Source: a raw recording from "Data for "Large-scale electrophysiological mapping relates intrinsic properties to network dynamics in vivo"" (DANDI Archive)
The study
The authors image voltage in about 320 layer 1 interneurons at once in barrel cortex of awake, head-fixed mice free to run on a treadmill, and ask how each cell's excitability and connections relate to network dynamics. Other sessions add optogenetic stimulation through co-expressed CheRiff; this one has none.

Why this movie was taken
It is part of a spontaneous-activity session in a male NDNF-cre::NPY-GFP mouse, 50 µm below the pia, shared as raw camera data so the analysis can be reproduced. Imaging is wide-field, one-photon, with light targeted at the cells. Soma-targeted Voltron with JF608 dims when a cell depolarises. Left: raw fluorescence; spots are cell bodies. Right: sign-inverted dF/F against each pixel's median in this clip, lightly smoothed; bright is depolarised, dark hyperpolarised, fine grain noise. Pixels are 7.43 µm. The clip runs 0 to 1.135 s, 150 frames 7.6 ms apart, each averaging 6 raw frames (787 Hz), so a spike lasts about one frame. The treadmill is still throughout. The excerpt was chosen for little brain motion and plentiful spikes; no motion or bleaching correction was made. Contrast is fixed; the view may be rotated or mirrored.

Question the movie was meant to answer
How does membrane voltage vary across these interneurons and over time without stimulation?

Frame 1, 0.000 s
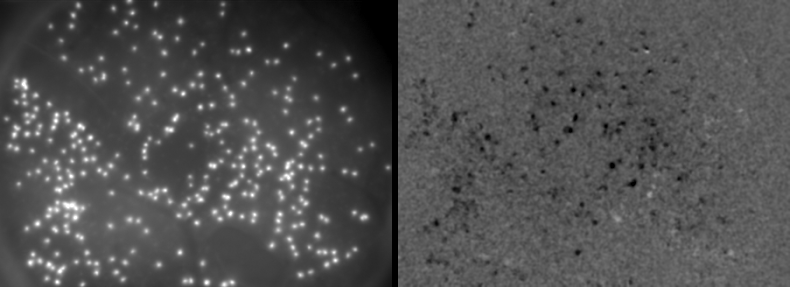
The filmed cells are layer 1 interneurons of barrel cortex, probably mostly NDNF-expressing given the mouse line. Each spot in the raw image is one soma carrying Voltron, and the cell-poor bands between them are probably surface vessels. Other work shows that NDNF cells, including neurogliaform cells, release GABA onto the apical dendrites of pyramidal cells and onto other interneurons. They receive long-range cortical, thalamic and neuromodulatory input, and many are linked by gap junctions. Shared drive and coupling can therefore move their voltages together, while each cell's own excitability helps decide whether it spikes. With no stimulation and a still treadmill, the recording asks how much of this voltage is common and how much is private.

At the start, dozens of cells scattered across the field sit below their own clip median, appearing as dark somata, so much of the population looks hyperpolarised together, as in a lull in excitatory drive or a spell of inhibition. The depth differs: some neighbours are strongly dark, many labelled cells are near baseline, and a few spots below the central cluster are faintly depolarised. No widespread spiking is evident. Uncorrected bleaching would also darken early frames, so later frames must show whether this state reverses.

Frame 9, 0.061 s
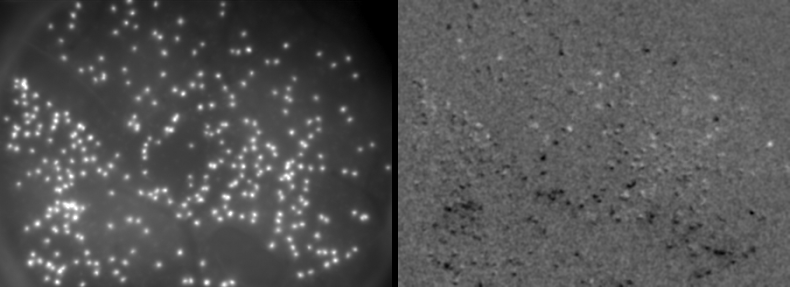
The shared hyperpolarisation lifts, but it moves down the sheet as it does so. It first deepens by 0.008 s. Upper-central cells are lowest by about 0.015 s and already recovering by 0.038 s, while the right-central cluster keeps sinking to about 0.046 s, then rises through its median by 0.061 s. The far lower-right cells, near or above their medians until 0.023 s, join from 0.030 s and are clearly hyperpolarised by 0.061 s, as are parts of the lower-left group. The abrupt recovery argues against bleaching as the main cause of the early darkness.

This order suggests that excitatory drive returns, or inhibition wanes, with a spatial lag. Long-range input arriving as a wave could do this, with gap junctions perhaps helping neighbours move together, but one brief passage cannot separate these. The lull also silences output: the authors' spike inference finds only 4 spikes among about 320 cells in the first 50 ms. Two upper cells stay depolarised across the last two frames, more like subthreshold depolarisation than single spikes. Paired bright and dark edges on many somata signal slight brain motion, so small single-cell changes are uncertain.

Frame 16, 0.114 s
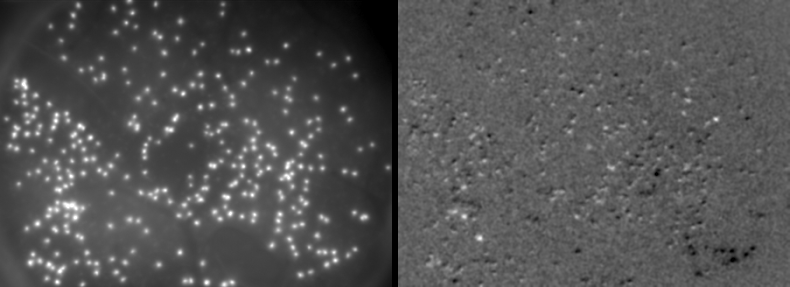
The interneurons now depolarise in local groups at different times. Cells in the right-central cluster rise above their medians together by 0.069 s, peak around 0.076 s and mostly fall back by 0.099 s, some dipping slightly below. As they fade, the lower-left group, hyperpolarised at 0.061 s, crosses baseline, and several of its cells are clearly depolarised by 0.107 to 0.114 s. The far lower-right group stays hyperpolarised throughout, beside a cluster that has risen and fallen. Output follows voltage: the authors' spike inference gives 42 spikes between 0.05 and 0.10 s, about ten times the count in the lull before.

A single uniform drive does not fit this. Spatially patterned excitation, perhaps a travelling cortical wave or separate inputs to different patches, probably moves each group, with local inhibition or waning input ending the brief depolarisation. Individual cells also diverge. One right-central cell is hyperpolarised from 0.091 to 0.107 s, and as it recovers a different cell about 0.13 mm away drops sharply at 0.107 s, so the two have separate private inputs or conductances. Most bright cells last several frames, favouring subthreshold depolarisation, with brief spikes probably hidden within it. Paired edges at 0.076, 0.099 and 0.114 s indicate motion, so the group trends are safer than single-cell flickers.

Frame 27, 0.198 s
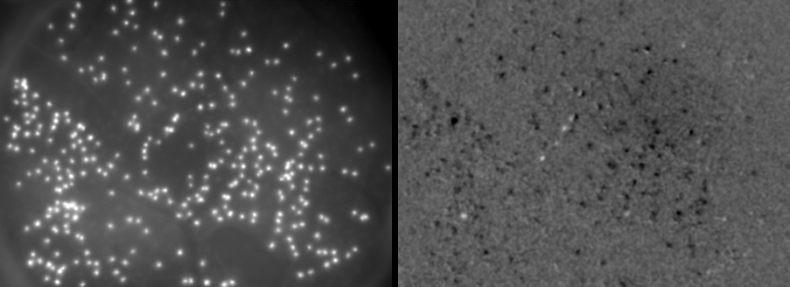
Hyperpolarisation returns to the interneurons, so the early lull was not a one-off or simple bleaching. The lower-left group, still partly depolarised at 0.129 s, shows cells below baseline by 0.145 s. The right-central cluster follows, with many somata darkening by 0.168 s and further through 0.183 s. By 0.198 s cells in both groups and the upper field sit below their medians. The lower-right group runs opposite, climbing from deep hyperpolarisation to near baseline by about 0.168 s. The authors' inferred spikes fall to 4 between 0.15 and 0.20 s, from 38 in the 50 ms centred on the depolarised phase before 0.15 s, so the lull again quiets output. Falling excitatory drive or patterned GABA release, arriving at different times, would fit; two lulls are too few to call a rhythm.

The right-central cell that dropped at 0.107 s stays strongly hyperpolarised until about 0.190 s and begins to release at 0.198 s, just as its neighbours sink. A private event lasting over 80 ms suggests its own inhibitory input or an intrinsic potassium conductance. A few somata lining the central cell-poor zone appear depolarised at 0.198 s, but motion could contribute. No synchronous spiking is evident.

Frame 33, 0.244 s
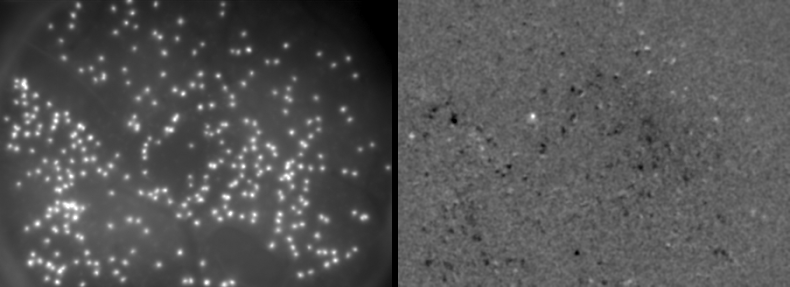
The interneurons' second shared hyperpolarisation peaks and then lifts gradually. Somata in the right-central cluster stay strongly hyperpolarised through about 0.213 to 0.221 s, then return toward baseline by 0.244 s. This recovery is slower per frame than that of the first lull and stops at baseline instead of overshooting, so decaying inhibition or slowly returning excitation fits better than a sharp incoming volley. Upper-right outer cells hardly join this lull and are slightly depolarised by 0.236 s, while some left and lower-left cells remain below their medians, again suggesting staggered input. A diffuse darkness outlasts the individual somata in the right-central cluster; it may be out-of-focus fluorescence.

Private voltage stands out against this shared change. The right-central cell that had been privately hyperpolarised since 0.107 s now reverses, and stays depolarised from 0.213 to 0.229 s among hyperpolarised neighbours, so it opposes its group in both directions. Relief from its own inhibition, or rebound from it, could cause this. One left-hand cell, hyperpolarised since about 0.18 s, remains strongly so at 0.244 s. Another, left of the central cell-poor zone, begins depolarising at 0.236 s and brightens sharply at 0.244 s, possibly a spike riding on a subthreshold rise.

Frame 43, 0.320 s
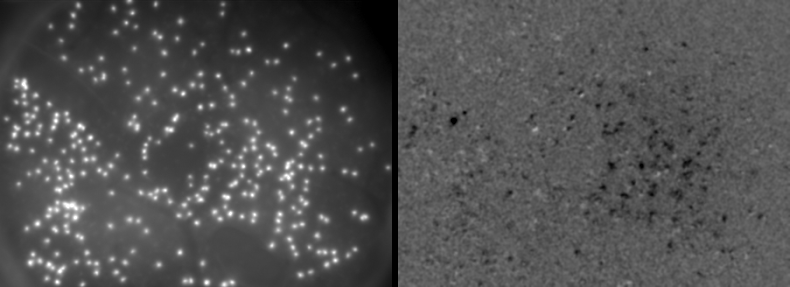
The right-central interneurons sink into a third shared hyperpolarisation before fully recovering from the second. Many stay slightly below their medians through 0.282 s. More somata darken at 0.289 s, the decline pauses until about 0.305 s, and by 0.320 s dozens are strongly hyperpolarised. The 0.244 s recovery was therefore only partial. This stepwise build-up suits successive GABAergic inputs or progressive loss of excitatory drive, with coupling perhaps helping neighbours align; voltage alone cannot separate these.

Timing differs between regions. Far lower-right cells, hyperpolarised from about 0.251 to 0.297 s, return mostly toward baseline as the right-central group deepens. The left and lower-left groups are near their medians around 0.29 to 0.305 s, then begin to dip weakly with the right-central cells by 0.320 s. This favours patterned input with a common part over either one uniform signal or fully separate ones.

One cell at the right edge of this cluster brightens at 0.274 s and most sharply at 0.282 s, but not at 0.267 or 0.297 s, probably a spike on a brief rise fired while its neighbours were hyperpolarised. The bright cell at 0.244 s is quiet by 0.259 s, strengthening the spike reading. The left-hand cell's private hyperpolarisation weakens around 0.259 to 0.267 s, then returns.

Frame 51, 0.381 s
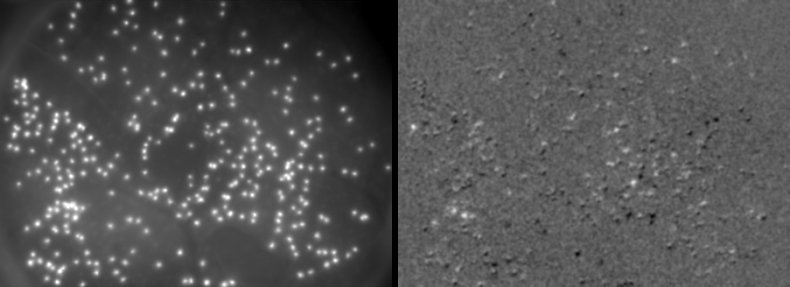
The third shared hyperpolarisation peaks and then reverses into a modest depolarisation. Right-central interneurons are most strongly hyperpolarised at about 0.328 to 0.343 s, and upper, left-hand and lower-left cells join more weakly. The lull then lifts over several frames: about a third of its depth is gone by 0.350 s, over half by 0.358 s, and the cluster nears its median by 0.381 s. Release therefore takes about as long as the fall, roughly 40 ms each, which leaves open whether excitation returns, inhibition is withdrawn, or GABAergic currents simply decay. Several inner somata rise above their medians by 0.373 to 0.381 s, so some renewed excitation probably contributes.

This time several lower-left cells depolarise at nearly the same time as the right-central ones, so the two groups are not in a fixed order. Common input could reach both here. Recovery is still incomplete: cells along the lower and right edges of the right-central cluster remain hyperpolarised. The left-hand cell's private hyperpolarisation persists to 0.373 s and is only about halved by 0.381 s.

The brightest right-central cell stays depolarised across the last two frames, favouring a subthreshold rise. Motion edges, clearest at 0.358 s, make weaker single-cell changes uncertain.

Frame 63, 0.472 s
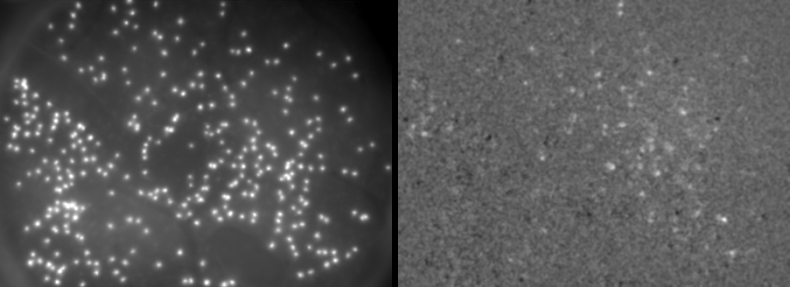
The right-central interneurons move from the third hyperpolarisation into a sustained depolarisation that builds unevenly. Several somata are above their medians at 0.396 s, the cells on the inner side slip back toward baseline at 0.411 to 0.427 s, and the group rises again by 0.457 s. At 0.472 s, with few motion edges, many somata from this cluster into the upper field are modestly depolarised. Renewed excitatory drive with waning inhibition probably holds them there. The diffuse glow around them could be out-of-focus fluorescence from neighbouring cells.

The lower-left group goes the other way: it fades after 0.396 s and is near or below baseline by 0.427 s. The rise shared at 0.381 s was therefore brief, and the two regions again follow different inputs.

One cell in the upper part of the cluster stays depolarised from about 0.427 to 0.472 s, favouring a subthreshold plateau over a lone spike. The left-hand cell noted before, never fully relieved, is strongly hyperpolarised again at 0.411 to 0.427 s and recovers by about 0.457 s. Its private hyperpolarisation has thus lasted, with partial breaks, since about 0.18 s, through the second and third lulls and the recoveries between. Inhibition or a potassium conductance of its own explains that better than shared input.

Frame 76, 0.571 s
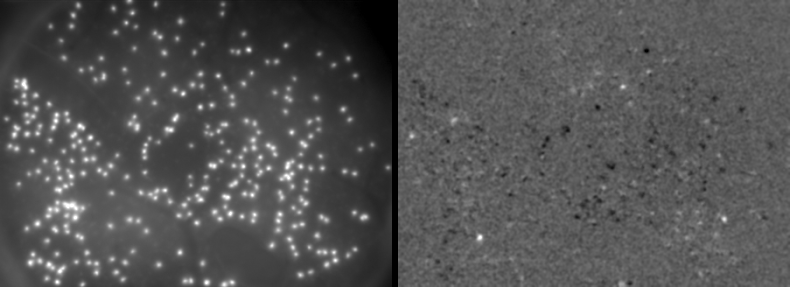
The right-central interneurons hold their depolarisation until about 0.556 s, then lose it within two or three frames and enter a fourth shared hyperpolarisation. This depolarised phase is the most productive so far: the authors' spike inference gives 47 spikes between 0.50 and 0.55 s, against 6 in the third lull. Cells along the cluster's lower, inner edge dip shallowly first, at 0.533 to 0.541 s, while others nearby stay depolarised. That dip weakens by 0.556 s, but by 0.571 s many somata across the cluster, the upper-right field and beside the central cell-poor zone are below their medians. This final drop is faster than the third lull's build-up, so synchronised inhibition or abrupt loss of excitation is more likely than slow decay.

Individual cells probably spike late in the depolarised phase. One right-hand cell rises from 0.503 s, peaks at 0.533 to 0.541 s, then falls below its median by 0.571 s, through afterhyperpolarisation or the shared lull. A lower-right cell brightens at 0.472, 0.518 and 0.571 s, suggesting repeated firing or brief inputs, and a lower-left cell brightens sharply as the cluster sinks. Motion edges at 0.488 to 0.518 s and 0.556 s obscure weaker changes.

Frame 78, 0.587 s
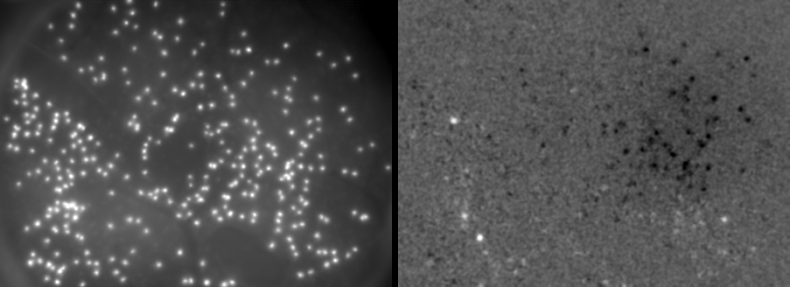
The fourth hyperpolarisation takes hold in the right-central and upper-right interneurons together. At 0.571 s somata across these fields are only just below their medians, and the most obvious dark cells are on the cluster's lower, inner edge and beside the central cell-poor zone. By 0.587 s dozens of right-central and upper-right cells are strongly hyperpolarised, while the inner-edge cells weaken toward baseline. Their dip is shallow and had already come and gone once, so it is probably a separate small input and not the origin of the deep lull. The near-simultaneous fall over about a millimetre suggests a synchronised loss of excitatory drive or GABA release onto the whole right side. Motion edges blur the middle of the transition at 0.579 s.

The lower-left group is spared. One of its cells stays strongly depolarised in all three frames, so its earlier sharp rise was more than a lone spike, perhaps a burst on a plateau. A neighbour above it joins by 0.587 s, and a left-hand cell, at the position of the one privately hyperpolarised until about 0.45 s, now brightens steadily. The lower-right cell also stays depolarised but fades. An upper-field cell bright only at 0.571 s probably spiked.

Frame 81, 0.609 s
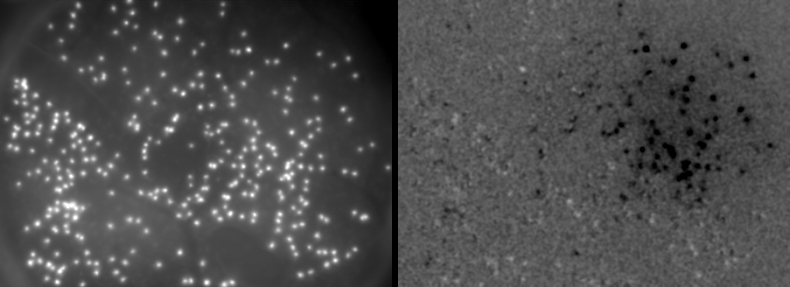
The fourth hyperpolarisation keeps deepening in the right-central and upper-right interneurons. Mostly the same somata darken steadily over about 20 ms, and weaker neighbours join them. By 0.609 s these include cells on the upper border of the central cell-poor zone, so the domain is starting to expand toward the middle of the field with staggered onset. This sustained, graded decline fits prolonged GABAergic inhibition or continued loss of excitatory drive better than one brief inhibitory volley. Gap junctions could help align neighbours. Diffuse darkness between somata is probably scattered or out-of-focus signal from the same cells.

The lower-left group still does not join the deep lull, but its private depolarisations end. The left-hand cell is much weaker by 0.594 s, and the brightest lower-left cell fades then and is near baseline by 0.602 s. Its lifetime of several frames supports a brief plateau or burst. The lower-right cell also returns to baseline. Motion edges at 0.602 s make small changes on the left uncertain.

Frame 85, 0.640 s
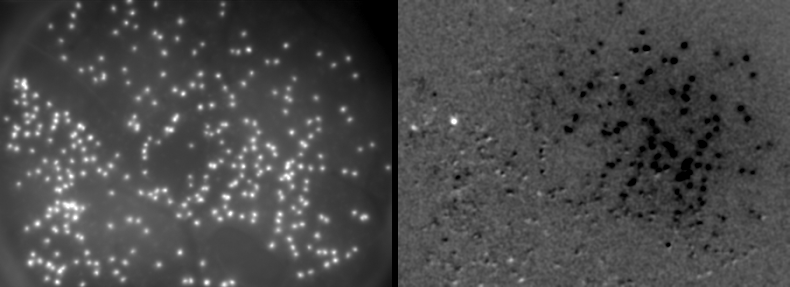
The fourth hyperpolarisation keeps recruiting interneurons, spreading from the right-central core toward the upper-central field and down the cluster's lower edge. Cells above and beside the central cell-poor zone that were only faintly below their medians at 0.609 s darken clearly by 0.625 s, and more upper-central cells join by 0.640 s. Far lower-right cells, spared at 0.609 s, begin to sink too. The core stays strongly hyperpolarised, though the fixed contrast may hide further deepening there. Recruitment over about 30 ms with no recovery behind it supports an expanding domain rather than a passing wave. Spreading loss of excitatory drive or prolonged GABAergic inhibition would fit, and this is now the broadest lull since the start.

Some lower-left cells dip weakly, so that group is no longer wholly spared, but motion edges at 0.617 and 0.640 s limit certainty. The left-hand cell that had faded at 0.594 s instead depolarises again from 0.617 s and is brightest at 0.640 s. This is the neuron that was privately hyperpolarised for about 250 ms earlier, so it now opposes the population in the other direction. Its persistence over four frames suggests private excitatory drive or a plateau, perhaps with spikes on top, outside the deeply hyperpolarised domain.

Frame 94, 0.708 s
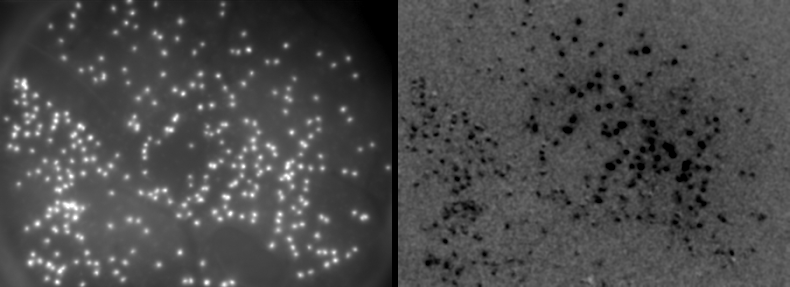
The fourth hyperpolarisation now reaches the left and lower-left interneurons, roughly 100 ms after the right-central group, while its far edge begins to recover. Left and lower-left somata are mostly near baseline at 0.670 s, start darkening by 0.686 s and are clearly below their medians by 0.701 s. Their compact dark somata make motion an unlikely sole cause. Meanwhile, upper-right and right-edge cells weaken, several nearing baseline by 0.708 s, although the right-central core stays strongly hyperpolarised.

This trailing recovery revises my expanding-domain reading: the lull now looks more like a broad, slow wave. Its onset moves from the right through the middle cells to the left at about 20 mm/s, the low end of the 20 to 40 mm/s reported for large voltage waves in mouse cortex emerging into wakefulness (PMC10015011). A travelling withdrawal of excitatory drive could produce it, as could separately timed GABAergic inputs. Gap junctions alone are unlikely to carry it: coupled layer 1 pairs in slices from young mice pass on only about 2% of a voltage change (PMC4987578).

The depolarised left-hand cell stays bright through 0.655 s, fades by 0.663 s and has lost its depolarisation by 0.686 s, so its private plateau ends around when its neighbours begin to sink.

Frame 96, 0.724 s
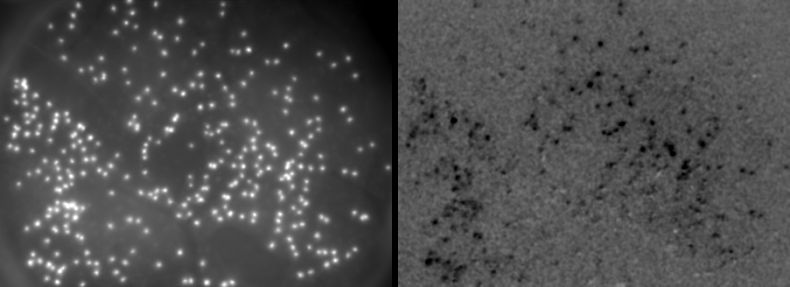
The right-central interneurons now leave the fourth hyperpolarisation quickly. Dozens of somata weaken together at 0.716 s and again at 0.724 s, so a lull that took roughly 100 ms to build and spread loses nearly half its remaining depth in about 15 ms. The inner and upper-central cells had taken about 70 to 110 ms to sink, so for them the exit is clearly faster than the entry. This favours returning excitatory drive, probably with inhibition withdrawn, over passive decay of slow GABAergic currents. The upper-right cells, which had sunk faster and began recovering earlier, do not share this asymmetry. The cells rise toward baseline without clear overshoot or synchronous spiking.

Release is staggered. Many cells along the cluster's lower, inner side approach baseline by 0.724 s, while a row above the central cell-poor zone and a few somata in the core stay clearly hyperpolarised. These stragglers may retain private inhibition, or simply have been driven deeper. The left and lower-left cells, which joined late, remain below their medians, and at least one left-hand cell deepens. This late exit supports a lagged, wave-like lull. Motion streaks at 0.724 s obscure small changes low in the cluster.

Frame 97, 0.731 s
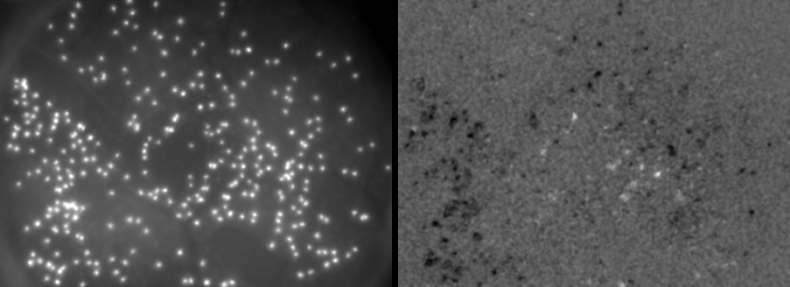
The right-central interneurons nearly complete their fast release, and some now overshoot into depolarisation. Within one frame the row bordering the central cell-poor zone returns almost to baseline, and most core stragglers weaken. This rapid exit makes lasting private inhibition unlikely for most of them; one tight pair in the core stays clearly hyperpolarised, though less deeply.

Several somata along the cluster's inner side, where release came first, rise modestly above their medians, as do two cells on the far border of the cell-poor zone. Rising past baseline strengthens the case for returning excitatory drive, although rebound from hyperpolarisation could contribute. One cell in the cluster is much brighter than its neighbours, possibly spiking, but one frame cannot separate a spike from a subthreshold rise. It is the same neuron that held the private hyperpolarisation between 0.107 and 0.190 s, so it can swing strongly either way.

The left and lower-left cells remain hyperpolarised, although both have begun to weaken, the upper-left cells most. The release therefore reaches this side with a lag, in keeping with the lagged wave.

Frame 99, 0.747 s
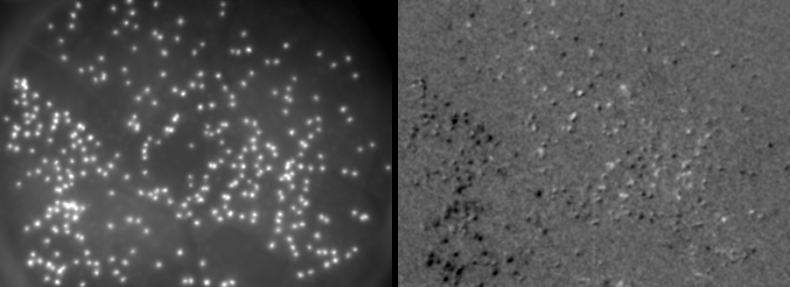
The fast release now spreads through the upper field, and the right-central interneurons shift from leaving hyperpolarisation to a scattered, modest depolarisation. The tight core pair that lagged is near baseline by 0.739 s, so its inhibition was delayed rather than lasting. Several upper-central cells also lose their hyperpolarisation within one or two frames. Cells on the upper border of the central cell-poor zone rise above their medians by 0.739 s, and others at the cluster's right side follow by 0.747 s.

Two inner-side cells stay depolarised in all three frames, which favours sustained excitatory drive. The brightest cell at 0.731 s drops by 0.739 s but keeps a weaker depolarisation, so it probably spiked on a subthreshold rise.

The lower-left group remains strongly hyperpolarised, leaving it opposite in state to the right side, consistent with the lagged wave. The upper-left cells have already lost over half of their depth, so recovery reaches the left from its upper part downward. A few core somata look dark again at 0.747 s, but motion edges make that uncertain.

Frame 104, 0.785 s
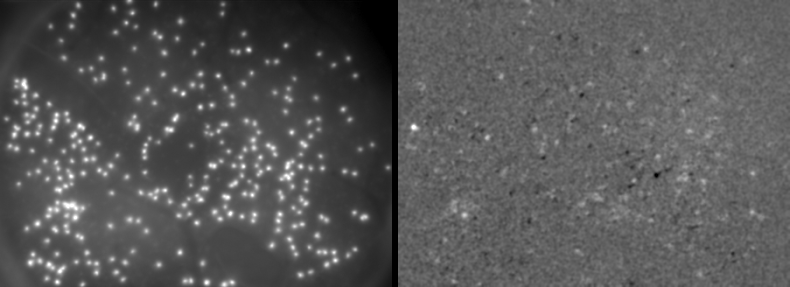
The left and lower-left interneurons now leave the fourth hyperpolarisation, about 20 ms after the right-central group on the left and 45 ms after it at the lower left, so the lull's late arrival here is matched by a late exit. Their release is gradual, building from 0.754 s; a few left-hand and lowest cells stay clearly hyperpolarised to 0.769 s, and most are at or above baseline by 0.785 s. A compact lower-left patch rises slightly above its median from 0.777 s. Returning excitatory drive reaching this side later and less synchronously would fit, as would slowly waning GABAergic inhibition.

The right side's modest depolarisation, strongest around 0.762 to 0.769 s, fades meanwhile, without a new shared lull. Private voltage then dominates. A cell on the left border of the central cell-poor zone is bright only at 0.754 s, probably a spike. A far-left cell depolarises from 0.769 s and keeps brightening, suggesting a plateau or burst. The right-central cell that was brightest at 0.731 s sinks below its median from 0.754 s and is strongly hyperpolarised by 0.777 s among near-baseline neighbours. This is its second private hyperpolarisation, so its own inhibitory input or potassium conductance is probably a recurring feature, perhaps triggered here by its firing.

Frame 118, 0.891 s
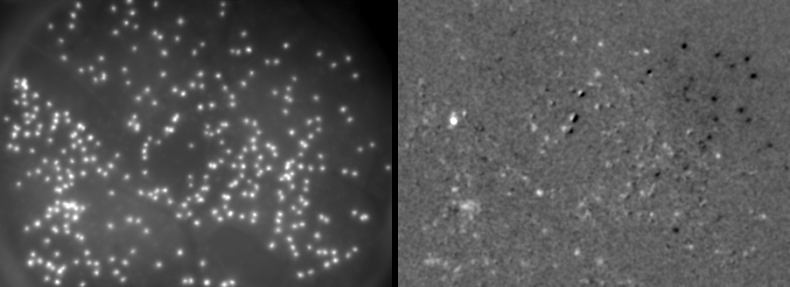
A fifth hyperpolarisation begins in the upper-right interneurons. These cells helped lead the fourth lull together with the right-central cluster; this time they sink ahead of it. Right-central cells are modestly depolarised together through much of this interval, most clearly at 0.853 s. By 0.876 s several upper-right somata are clearly hyperpolarised, and by 0.891 s about a dozen are, reaching the cluster's outer edge while most of the cluster is at or above its median. Local loss of excitatory drive or GABA release onto this field would both fit. Motion edges grow at 0.876 to 0.891 s, but most of these dark somata lack bright partners. Levels between lulls have crept up everywhere since the start, probably through bleaching, so modest depolarisations are overstated here.

Private plateaus are prominent on the left. The far-left cell's depolarisation ends by 0.800 s. The left-hand cell that was bright during the fourth lull is depolarised again from 0.800 s, strongly from 0.823 to 0.891 s, favouring a plateau or burst over a lone spike. The lower-left cell that flared at 0.571 s does so again from about 0.838 to 0.868 s. A right-central cell peaks at 0.876 s and then fades, possibly spiking on the shared rise. The private right-central hyperpolarisation ends abruptly at 0.807 s.

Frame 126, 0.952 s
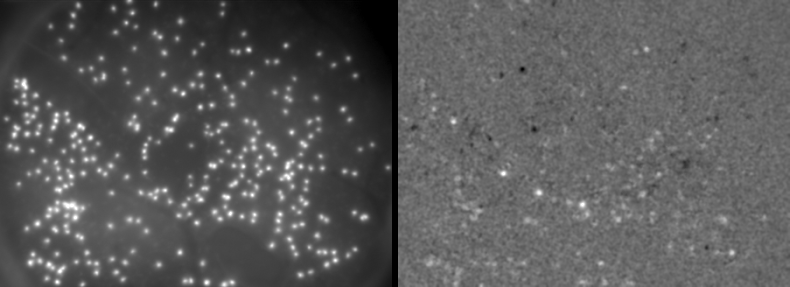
The fifth hyperpolarisation moves inward from the upper-right field into the right-central interneurons, then ends abruptly. The outer somata are already dark at 0.899 s; inner neighbours join from 0.914 s, and a tight core group is deepest at about 0.922 to 0.945 s. Outer cells weaken from about 0.929 s, and by 0.952 s the core is only faintly dark while several nearby somata exceed their medians. It starts on the same side as the fourth lull but spreads less far, so a recurring input to this side, varying in strength and reach, is a plausible source. Fast release again suggests returning excitation.

The lull stays bounded: cells along the cluster's lower side remain modestly depolarised, and the lower-right cells rise to their strongest depolarisation at about 0.922 s, when the upper-right cells are low. Scattered upper-left cells hyperpolarise from 0.914 s, two strongly at 0.952 s, perhaps a separate input.

The left-hand plateau breaks up from 0.899 s, with a weaker flare at 0.914 to 0.922 s. One right-central cell brightens through 0.899 s, then is quiet by 0.914 s, possibly spiking. Three cells below the cell-poor zone are bright at 0.952 s; one had brightened at 0.914 s, suggesting repeated events. Motion limits detail at 0.899 and 0.929 s.

